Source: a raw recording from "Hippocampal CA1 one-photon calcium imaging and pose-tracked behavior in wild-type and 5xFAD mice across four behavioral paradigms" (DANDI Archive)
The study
The authors imaged dorsal hippocampal CA1 in freely moving mice with a head-mounted miniscope through a GRIN lens, in three open-field paradigms and a contextual fear task. The collection is meant for asking how CA1 cells represent place, movement, objects and context across days, genotypes (wild-type, 5xFAD Alzheimer's model) and treatments (saline, MK-801).

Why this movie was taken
It is one recording of many: wild-type female F28, 11 months old, on day 1 of 3 in a round 98 cm arena, no injection that day. Virally expressed GCaMP6s brightens as calcium rises. Left: fluorescence. Right: local rise above each pixel's 30th percentile in the clip, diffuse background removed, black 0 to white +91.4%; field-wide changes show only on the left. Pixels 2.42 µm. The clip starts 84 s into the session and lasts 59.43 s: 178 frames, about 0.33 s apart, each averaging 10 raw frames, so fast events are blurred. The source was motion-corrected and lossily compressed. The mouse itself is not shown. Scoring gives speeds of 3-19 cm/s (2 s means), rearing at 3.7-4.2, 12.6-14.7, 26.8-27.3, 27.9-28.6, 31.9-32.6 and 40.0-41.5 s, and changes of arena zone.

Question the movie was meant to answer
Which spots in CA1 change in brightness, when, and does this relate to the mouse's position, speed or rearing?

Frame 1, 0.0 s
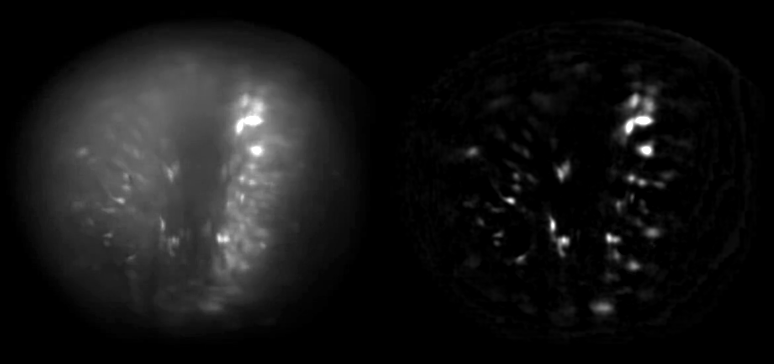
Dorsal CA1 of a freely moving mouse is viewed from above through a GRIN lens, and the compact spots are probably pyramidal cell bodies, with some thin, tapered ones perhaps being processes or cells seen obliquely. When such a cell fires, especially in bursts, calcium enters through voltage-gated channels and binds GCaMP6s. The sensor brightens quickly but dims over a second or more, so each flash outlasts its spikes. In other work, many CA1 pyramidal cells fire in restricted places, and speed, head direction and behaviour modulate them, so a walking mouse should recruit changing, sparse subsets. This recording asks whether that holds here, as the wild-type animal explores and rears in a round arena.

The network is already active 84 s into the session, while the mouse crosses the centre zone. A few dozen scattered cells stand above their own low-activity level, strongest in a tight group beside the dark central band, while many neighbours are quiet. That band is probably a large vessel or a gap in labelled tissue, since it shows no cell signals now and little diffuse glow. No rear is scored now, but some cells may be fading from spikes before the clip began, when behaviour is not given. One frame cannot separate rise from decay, or show place tuning.

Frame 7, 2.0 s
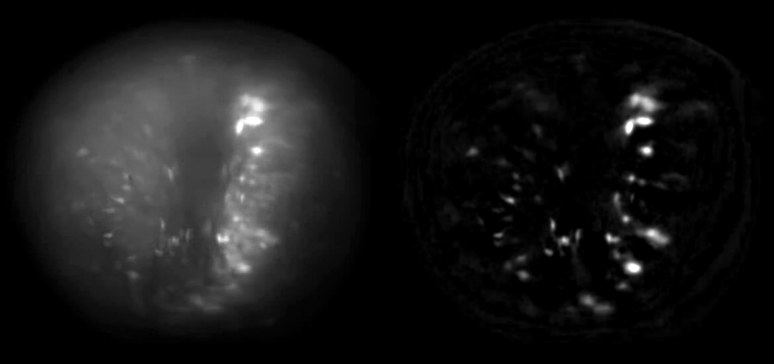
CA1 is swapping part of its active set, as some cells lose calcium while others fire. The V-shaped pair and the elongated cell on one bank of the dark band dim gradually over the two seconds. This bears out the earlier suspicion that some cells were fading from spikes before the clip, as calcium is pumped out and GCaMP6s slowly releases it.

On the opposite bank, two cells farther down climb from about 0.7 s and stay bright. Such a stepwise climb suggests repeated spikes adding calcium faster than it clears. Other cells join one at a time: a thin one near 1.0 s, a small neighbour by 1.3 s, and another across the band at 2.0 s. These staggered, opposite changes argue against a shared focus shift or brain movement.

The brightest group barely changes on the display, but it is clipped at maximum, so neither continued firing nor early decay can be read from it. No rear is scored, so the turnover happens without rearing. The mouse leaves the centre zone at 0.5 s and nears the wall by 2.3 s, slowing from 17 to 7 cm/s, so walking through new places could drive it.

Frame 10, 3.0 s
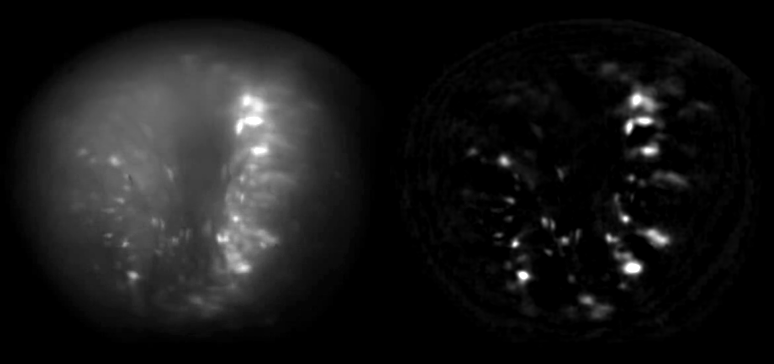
CA1 now recruits most of its new cells on the V-shaped pair's bank, which had mainly been losing signal. Three well-separated cells there start rising by 2.4 s and are bright by 2.7 s, then change little. That quick climb and plateau fits short bursts loading GCaMP6s with calcium, with slow unbinding holding the signal up. One of them shows a faint, thin extension at 2.7 s, possibly a dendrite also filling with calcium. A fourth cell appears beside the thin one from 2.7 s.

On the other bank, the spot below the brightest group broadens sideways, probably because an overlapping neighbour joins in, and a hazy elongated source strengthens, perhaps a deeper, out-of-focus cell. Meanwhile the V-shaped pair and small cells near the band's lower end keep dimming.

Near-synchronous recruitment of scattered cells could reflect shared input as the mouse enters a new place or changes speed. All of this precedes the rear scored at 3.7 s, so it is not a response to it, though preparatory activity cannot be excluded.

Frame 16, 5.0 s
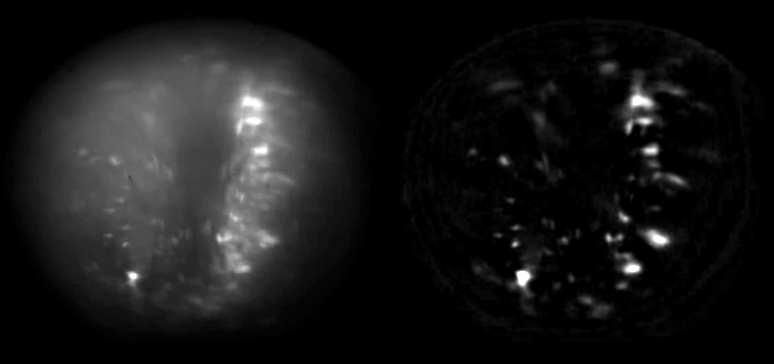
CA1's scattered recruits now diverge while the glow across the upper part of the field rises around a rear. On the V-shaped pair's bank, the lowest bright cell gains signal until about 4.7 s, implying further spikes, while two recruits above it fade as calcium clears. The haze around the lowest cell could be its dendrites, nearby neuropil or scattered light. The V-shaped pair fades further.

Across the band, the hazy elongated source strengthens and a small neighbour joins the pair near the band's lower end by about 4.0 s. In the brightest group the light shifts between adjoining sources, so overlapping cells probably trade activity. From about 4.4 s, faint streaks appear beside the band on the V-pair's bank, possibly processes or out-of-focus cells.

The rear at 3.7-4.2 s has no sharp flash locked to its start, but a slower rise brackets it. Diffuse fluorescence peaks at 3.4 s, about 8% above its level at 2 s, and a blurred source lights at the band's top by then; both remain elevated through the rear. This could be neuropil activity preparing the rear or a focus change as the head lifts, and the mouse is also at the wall. One rear cannot separate rearing tuning from place or ongoing firing.

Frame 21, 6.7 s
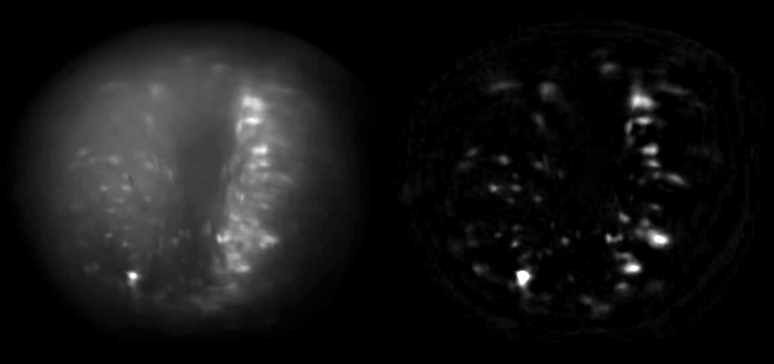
CA1 again brings in a fresh subset, mostly on the V-shaped pair's bank, while earlier cells wind down. A soft-edged source high on that bank gains signal from 5.4 s and levels off by about 5.7 s, probably an out-of-focus cell. Midway down, two neighbouring cells start faintly around 6.0-6.4 s and are clear by 6.7 s, so calcium is still entering as this interval ends. One of the streaks noted earlier strengthens until about 6.0 s and then fades, a transient that favours a real, blurred cell or process over static background.

Across the band, a small cell below the brightest group brightens early and holds, and a neighbour joins the hazy elongated source from about 5.7 s. The brightest group itself gradually loses signal, suggesting its firing has slowed. The lowest bright cell looks constant only because its display is clipped: its fluorescence has begun to fall since about 5 s, so its main burst is probably over.

The late recruits rise two seconds after the rear ended, with none scored now, so rearing does not readily explain them. The mouse has left the wall and is crossing the middle zone, speeding up from 5 to 15 cm/s, so a new position or speed could.

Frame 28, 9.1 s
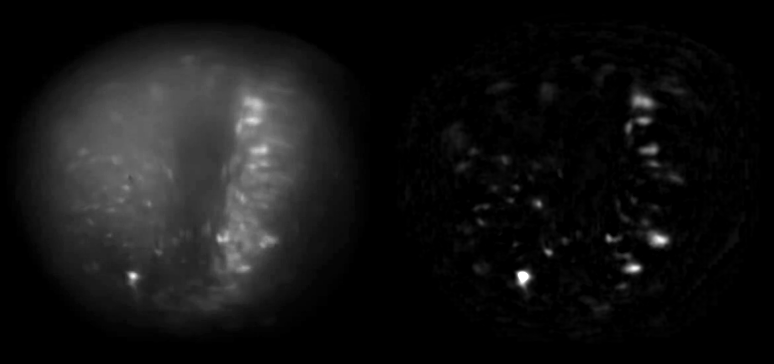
CA1 now loses more active cells than it gains, as calcium clears from the earlier recruits faster than new firing replaces it. On the V-shaped pair's bank, the two midway neighbours and the soft-edged source fade over the two seconds, so their firing was probably brief. Across the band, the brightest group and the hazy elongated source also dim, more gently. The lowest bright cell stays white on the clipped display, but in the fluorescence view it too is declining smoothly, so it needs no continued burst, only slow calcium clearance.

Recruitment continues one cell at a time on the V-pair's bank. A broad, faint source near its outer edge appears by about 8.1 s, probably out-of-focus cells or neuropil. A small cell near the band's lower end switches on by 8.4 s and holds, and another above it brightens abruptly at 9.1 s, consistent with a fresh burst.

On the opposite bank, a thin streak leading up from a small cell beside the band strengthens by 7.4 s, then weakens, possibly a dendrite. No rear is scored here, so these onsets are not rearing responses. The mouse enters the centre zone at 7.1 s, so the falling activity could reflect leaving earlier place fields.

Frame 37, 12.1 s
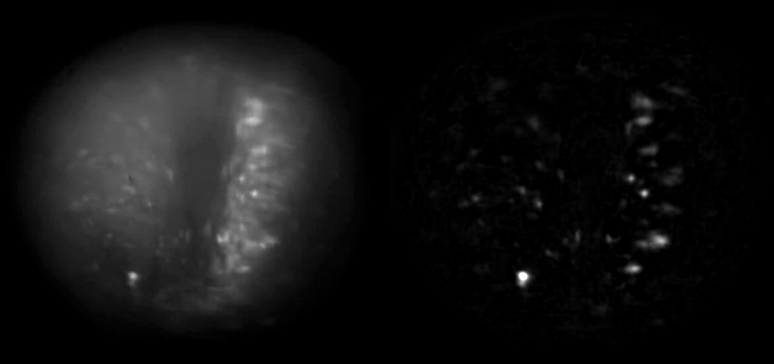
CA1 quietens further overall, and what new firing there is moves to the brightest group's bank. The bright area in the active view about halves as older cells lose calcium. On that bank, two compact cells between the brightest group and the lower pair, both barely visible at 9.4 s, are clear by 10.1 s. The one nearer the band peaks around 10.4-10.7 s and then dims, consistent with a short burst. Its neighbour climbs until about 11.4 s and holds, so it probably fires later or longer. Their overlapping but offset time courses suggest partly shared drive rather than one synchronous event. Hazier sources on the outer side also strengthen, and one joins the inner side of the lower pair's upper cell by 10.7 s.

Across the band, the cell that flashed at 9.1 s peaks around 9.4 s, is joined briefly by neighbours at 10.1 s, then fades, supporting a brief burst. The brightest group keeps dimming, and the lowest bright cell also fades steadily beneath its clipped display. At 12.1 s a thin source appears beside the band's lower end.

These onsets precede the rear scored at 12.6 s, so they are not responses to it. They occur while the mouse is in the centre zone at 5-7 cm/s, so place remains a candidate.

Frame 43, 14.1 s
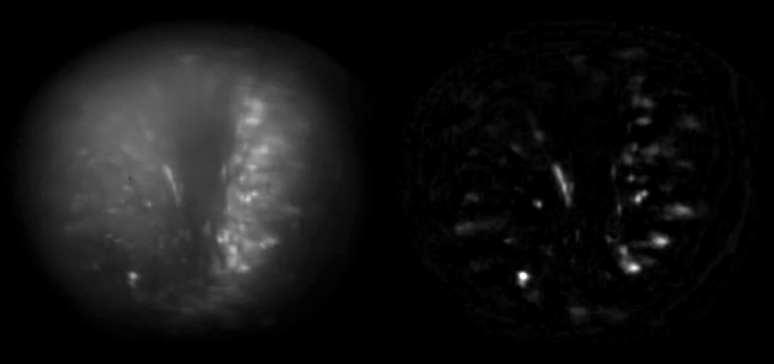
CA1 recruits cells in two waves as the mouse rears (scored 12.6-14.7 s). On the V-pair's bank, a slender source beside the band starts by 12.4 s and is bright by 12.8 s, when a compact cell farther from the band also strengthens. The slender source lies where one limb of the V-shaped pair was bright at the start, so it is probably the same cell firing again. It then holds, consistent with continued calcium entry, while the compact cell dims by 14.1 s. Across the band, a hazy outer source climbs from 12.8 s, probably an out-of-focus cell.

The second wave begins at 13.8 s. A small cell lights beside the two compact cells across the band, another starts beside the lower pair's lower cell, and the slender source lengthens downward, possibly as a dendrite fills or an aligned neighbour activates. By 14.1 s the diffuse glow has risen about 8% in 0.7 s, a broad source appears on the V-pair's outer side and thin lines appear along the band's opposite edge. The image shows no sideways jump then, so wider neuropil activity or a change in focus fits better than lateral brain movement.

The slender source starts around or just before the rear, as the mouse also crosses out of the centre zone (12.7 s), so only the later onsets clearly fall within it; rearing tuning remains unproven.

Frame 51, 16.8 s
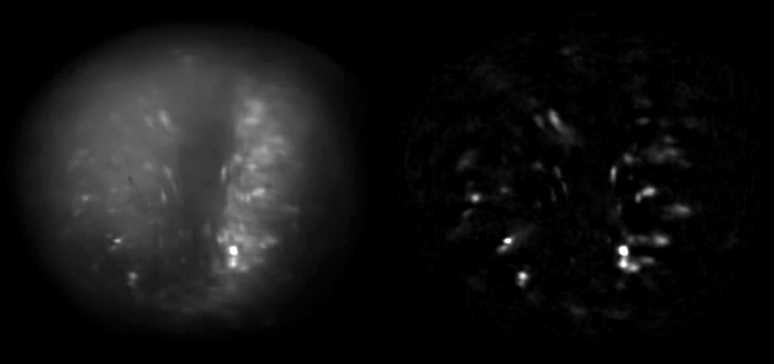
CA1 hands activity to a new set of cells as the rear ends (scored to 14.7 s). The strongest burst comes at the band's lower end on the brightest group's bank: two adjoining cells, faint since 13.8 s, brighten steeply until about 15.4 s. The upper one then stays clipped on the display, so its decay cannot yet be followed. Because this rise begins within the rear and runs past its end, it could reflect rearing, the descent, or place.

On the V-pair's bank, the slender source and its compact neighbours fade, so their drive has probably stopped. A small cell above the lowest bright cell switches on by 15.4 s, a neighbour joins by 16.5 s, and a farther outer cell follows. High beside the band, an elongated source with a hazy tail appears by 16.5 s, perhaps a cell with its dendrite. These onsets follow the rear.

The broad outer source recedes, but the raised diffuse glow outlasts the rear by about two seconds, only slightly lower at 16.8 s. A thin source on the band's opposite edge strengthens by 15.1 s and persists. Both favour lasting activity over a brief shift tied to the rearing posture.

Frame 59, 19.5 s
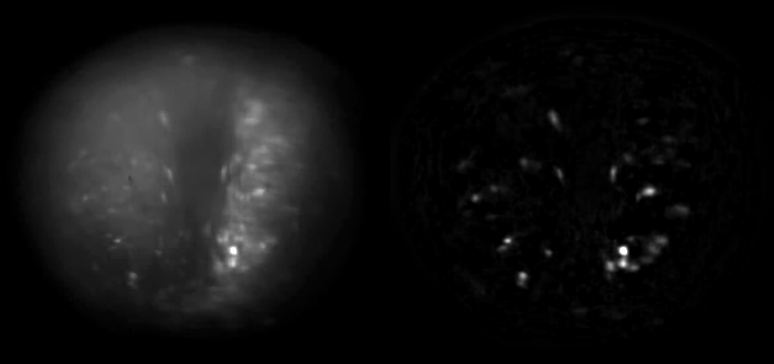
CA1 is mostly shedding calcium now, with only a few brief recruits replacing the earlier cells. The diffuse glow also drops, mainly after about 17.5 s, just as the mouse enters the centre zone. On the V-pair's bank, the elongated source high beside the band loses its hazy tail by about 17.8 s and then dims steadily, as does the cell above the lowest bright one. The slender source beside the band brightens again at 17.8 s. A small cell near the band's lower end is faint at 17.1 s and clear by 17.8 s. Both are weaker by 19.1 s, consistent with short bursts.

Across the band, a set-back cell climbs until about 18.1 s. The adjoining pair at the lower end looks unchanged only because its upper cell is clipped; that cell's unclipped rim falls by about a quarter to a third from 16.8 to 19.5 s. The pair therefore probably fired around the end of the rear and is clearing calcium slowly, with no further spikes needed. A neighbour on the pair's band side emerges around 18.5 s and strengthens by 19.1 s while hazier outer sources fade. No rear is scored here, and lingering brightness alone does not show whether the pair is rear-related or place-related.

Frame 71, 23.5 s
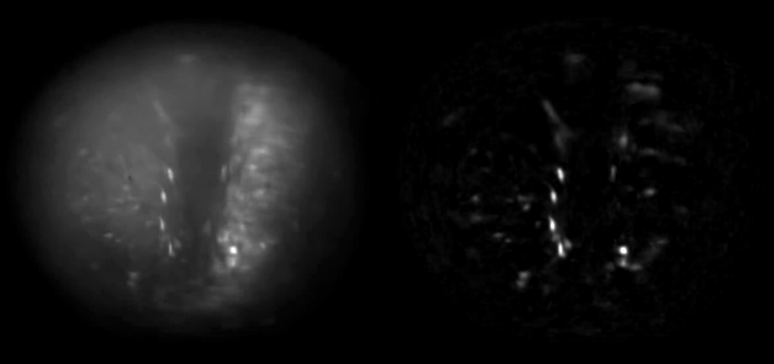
CA1 now recruits a line of cells along the band on the V-pair's bank, one after another from top to bottom. The slender source, dim until 20.8 s, strengthens by 21.5 s and nears display saturation by 22.2 s. The next two cells below are bright by 22.8 s and a fourth by 23.5 s, while the first persists. The third lies where the elongated cell was bright at the start, so at least two members are active again. The quick rises and slow decay fit bursts loading GCaMP6s. The order could reflect spreading shared input or successive place fields, since the mouse leaves the centre zone at 21.8 s and reaches the wall at 23.7 s at about 14-15 cm/s. A sideways tissue shift is an unlikely cause, because surrounding tissue moves only about 1 µm; a change in depth or in a vessel's width is not excluded.

Above the chain, the elongated source gives way to a longer, hazy streak by 22.8 s, perhaps a process or a focus change. Across the band, the brightest group and its outer neighbours dim, while the upper cell of the adjoining pair stays bright but is slowly fading.

No rear is scored, and the slender source has now brightened twice outside rearing, which weakens the case for rearing tuning.

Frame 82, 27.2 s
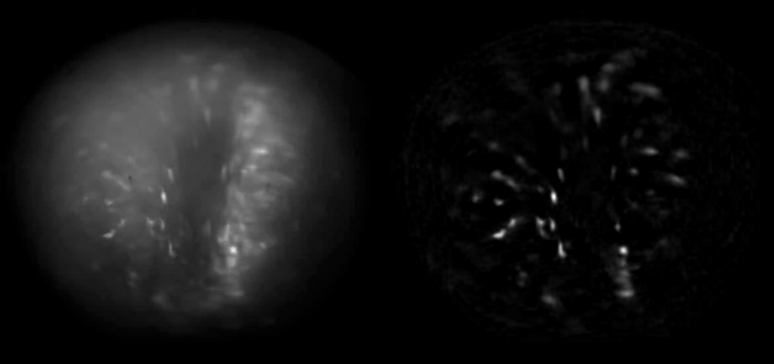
CA1 enters one of its busiest spells as activity spreads from the chain beside the band into the tissue behind it, while the mouse runs along the wall at about 16 cm/s. A curved source joins the chain's third member by 24.2 s and strengthens until about 25.9 s. A thin line trailing outward from the second member fills in between 24.8 and 25.5 s, and a branched source farther out strengthens until 27.2 s. The second member stays bright while the slender source dims, so they do not share one time course. Calcium entering dendrites could draw such lines, but overlapping cells stretched radially by the GRIN lens could too. Sideways tissue movement stays within about 1 µm, so separate calcium signals are more likely than a lateral shift.

Blurred sources at the band's top strengthen from about 25.2 s and sharpen into elongated, separate spots by 26.5-27.2 s. Across the band, small sources emerge below the adjoining pair by 25.9 s, while the pair's outer hazy neighbour fades.

Most onsets precede the rear scored at 26.8 s, so the rear itself did not trigger them. The band-top sources begin more than a second before it, as they did shortly before the first rear, so wall approach, preparation to rear or a head movement are candidates.

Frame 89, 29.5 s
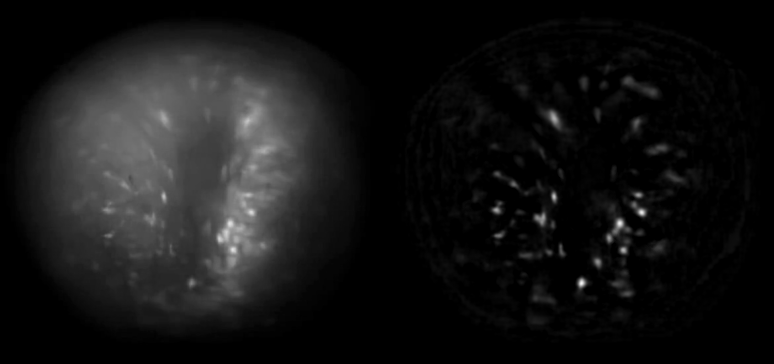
CA1 peaks at the band's top around the two rears and then shifts its recruitment to the brightest group's bank. The elongated spots at the band's top are strongest at 27.5 s, as the first rear ends, and fade through the second (27.9-28.6 s). This could be cells active around rearing, but their blur leaves a focus change possible.

Two or three adjoining cells partway down the brightest group's bank are faint at 27.5 s and clear by 27.9 s, and the outermost strengthens through 28.9-29.2 s. Nearer the band, cells just above the adjoining pair then switch on in turn at 28.9, 29.2 and 29.5 s, probably through bursts in neighbours sharing some input. At the band's lower tip, a compact cell goes from undetectable at 27.9 s to near display saturation by 28.9 s, as a strong burst would.

On the V-pair's bank, the elongated source high beside the band returns by 27.9 s and holds. The branched source and lowest chain member dim in place while the curved source's neighbour brightens, which favours separate calcium signals over a common tissue shift.

The tip cell's onset falls within the second rear. The cells above the pair follow that rear, so descent, place along the wall or speed are equally plausible drivers.

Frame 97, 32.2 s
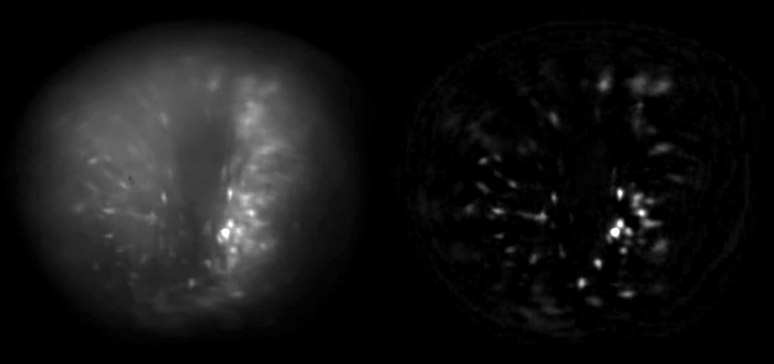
CA1 concentrates its firing in a compact neighbourhood on the brightest group's bank, where cells switch on one after another while the mouse is at the wall. Just above the adjoining pair, the cell that was active at 29.5 s is joined by a lower neighbour, weak at 29.9 s, bright by 30.6 s and near display saturation through 32.2 s, which suggests repeated spiking. Farther up beside the band, another cell emerges at 30.9 s and is very bright by 31.9 s. These staggered onsets fit overlapping but distinct inputs, and all precede the rear scored at 31.9 s, so rearing did not trigger them.

Across the band, the high elongated source fades. A compact cell lower down brightens by 31.2 s, then a thin line extends outward from it, possibly its dendrite filling with calcium or an aligned neighbour.

By 31.6 s, just before the rear, hazy sources at the band's top and the adjoining bank strengthen or change shape together, one of them where a spot lit around the 26.8 s rear. The tissue image shifts by nearly 1 µm at the same moment, so a small focus change with head movement is as plausible as neuropil activity.

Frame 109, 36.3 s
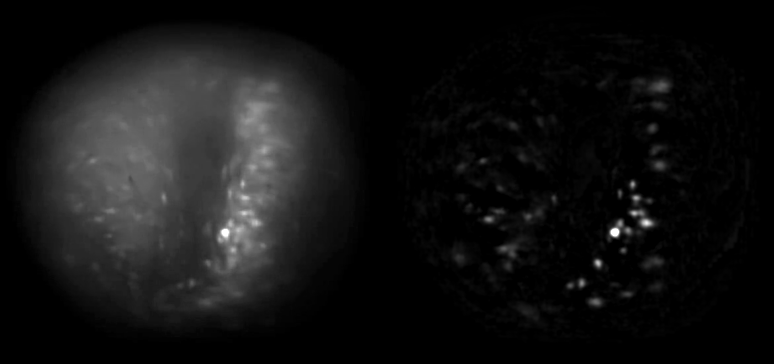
CA1's firing moves outward within the active neighbourhood on the brightest group's bank as the mouse comes down from its rear (ended 32.6 s) and leaves the wall at 34.2 s. One cell beside the dark band holds near its peak until about 35 s, as repeated spiking would allow, then starts to fade beneath its clipped display; its upper neighbour and the cell farther up that edge dim steadily as calcium clears. Three cells set back from the band strengthen at 32.9-33.6 s, and another switches on above them by 34.2 s. High on that bank a compact cell rises by 33.6 s and holds. Near the tip, the earlier cell fades as a neighbour brightens a second time. All this could reflect descent, new positions or speed.

On the V-pair's bank, the compact cell and its thin line fade together, fitting a shared calcium source. A diffuse brightening then travels down that bank from 34.2 s, its front covering roughly 0.2 mm in about a second. A uniform focus shift would not travel this way. Neuropil activity, blood flow or glial calcium could, although it is far faster than the 5-25 µm/s calcium microwaves reported with viral indicators in CA1 (PMC11265795).

The hazy sources at the top outlast the rear, the outer one still visible at 36.3 s, which weakens a brief focus shift.

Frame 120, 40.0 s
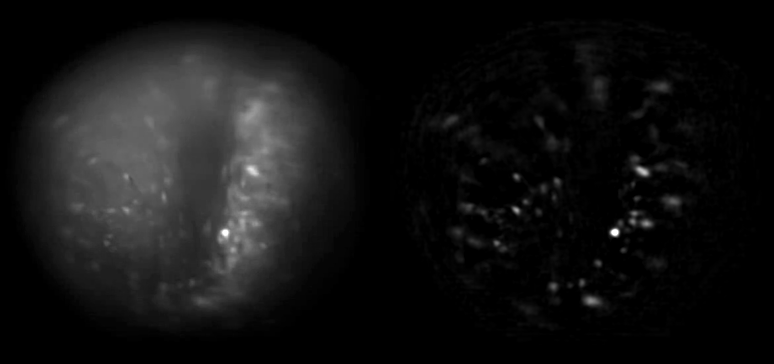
CA1 now passes activity from the compact neighbourhood to a cell farther up the same bank, and then to several cells across the band. That upper cell is faint at 36.9 s, clear by 37.6 s and larger by 39.3 s, suggesting repeated spiking or an overlapping partner. The neighbourhood cells dim slowly, and the brightest of them, though still white on the clipped display, loses about a third of its signal at its rim. Its high starting level and slow clearance can account for its outlasting the others.

On the V-pair's bank, the diffuse brightening reaches the lower part by about 36.9 s and then fades. A cell near the band peaks around 36.9 s and fades over about two seconds, as after a brief burst. Lower down, a thin curved line links to active cells at 38.3-38.6 s and is gone by 39.3 s, perhaps a process briefly filling with calcium. A scattered set near the band then appears by 39.3 s, and another cell joins by 40.0 s. One lies at the end of a dark streak, probably a small vessel, so a slight tissue shift could contribute.

These onsets mostly precede the rear scored from 40.0 s. Hazy sources at the band's top also begin by 39.3-39.6 s, before it starts; similar signals accompanied the rears at 3.7, 26.8-28.6 and 31.9 s, so preparatory activity or head movement affecting focus are both possible.

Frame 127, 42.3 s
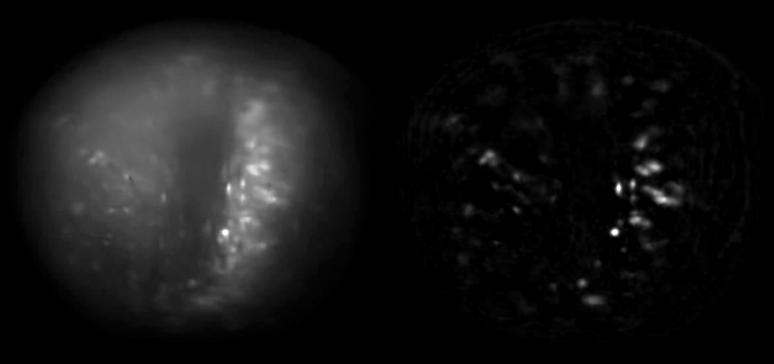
CA1 moves its activity back to the brightest group's bank as the rear (40.0-41.5 s) ends. During the rear, the scattered set near the band on the V-pair's bank loses calcium, so rearing does not sustain these cells. Farther out on that bank, a source emerges by 41.0 s and strengthens after the rear.

Across the band, the upper cell gains a distinct outer neighbour by 40.6 s, showing that closely packed cells can blend there. Between 41.0 and 41.6 s, a small cell and elongated sources set back from the band brighten. A cell at the band's edge then appears by 42.0 s and is very bright at 42.3 s, as another rises higher up. So many cells rising within about a second, together with a jump of about a tenth in that bank's glow between 41.6 and 42.3 s, suggest bursts driven by strongly shared input, perhaps from descent, a new position or speed. The band-edge cell also fired at about 31 s by the wall, whereas the mouse is now in the middle zone, so it is not tied to one arena ring. The cell that has been clipped since about 31 s keeps fading slowly.

The haze at the band's top changes shape around the rear's end but remains at 42.3 s, leaving focus shift and neuropil activity unresolved.

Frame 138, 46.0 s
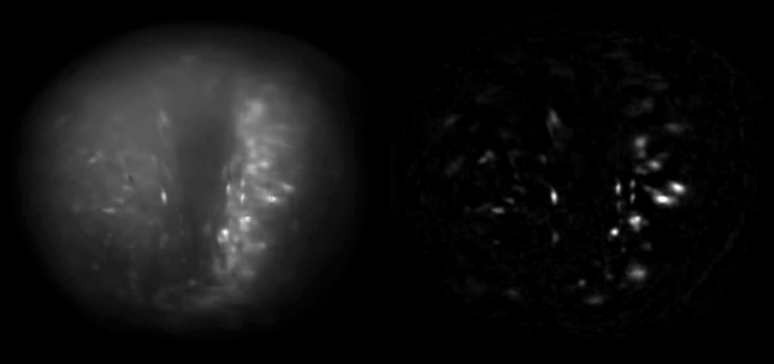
CA1's post-rear burst on the brightest group's bank peaks and starts to clear, and it then recruits cells across the band. Set back from the band, an elongated source strengthens while its outer neighbour, hazy at 42.3 s, sharpens by 43.0 s. Both look constant from about 44.3 s because the display is clipped, but in the fluorescence view they peak around 44 s and decline by 46.0 s. A lower, blurred source emerges at 43.0 s and holds from about 44.3 s. The band-edge cell and two small cells behind it peak near 43.0 s, then dim slowly as calcium clears. The long-lasting cell below them, fading for several seconds already, now drops visibly below display saturation.

On the V-pair's bank, the high elongated source returns by 43.6 s. The chain's second member, faint at 44.3 s, becomes very bright by 45.3 s with a thin line above it, possibly a dendrite; this looks like a second strong burst of the cell that fired at 22.8 s.

The haze at the band's top fades, roughly two seconds after the rear, while cells keep separate time courses. The second member's burst comes with no rear scored, as the mouse runs into the centre zone at about 19 cm/s, its fastest in the clip. Its earlier burst came on the way out of that zone, so a place or speed influence is possible.

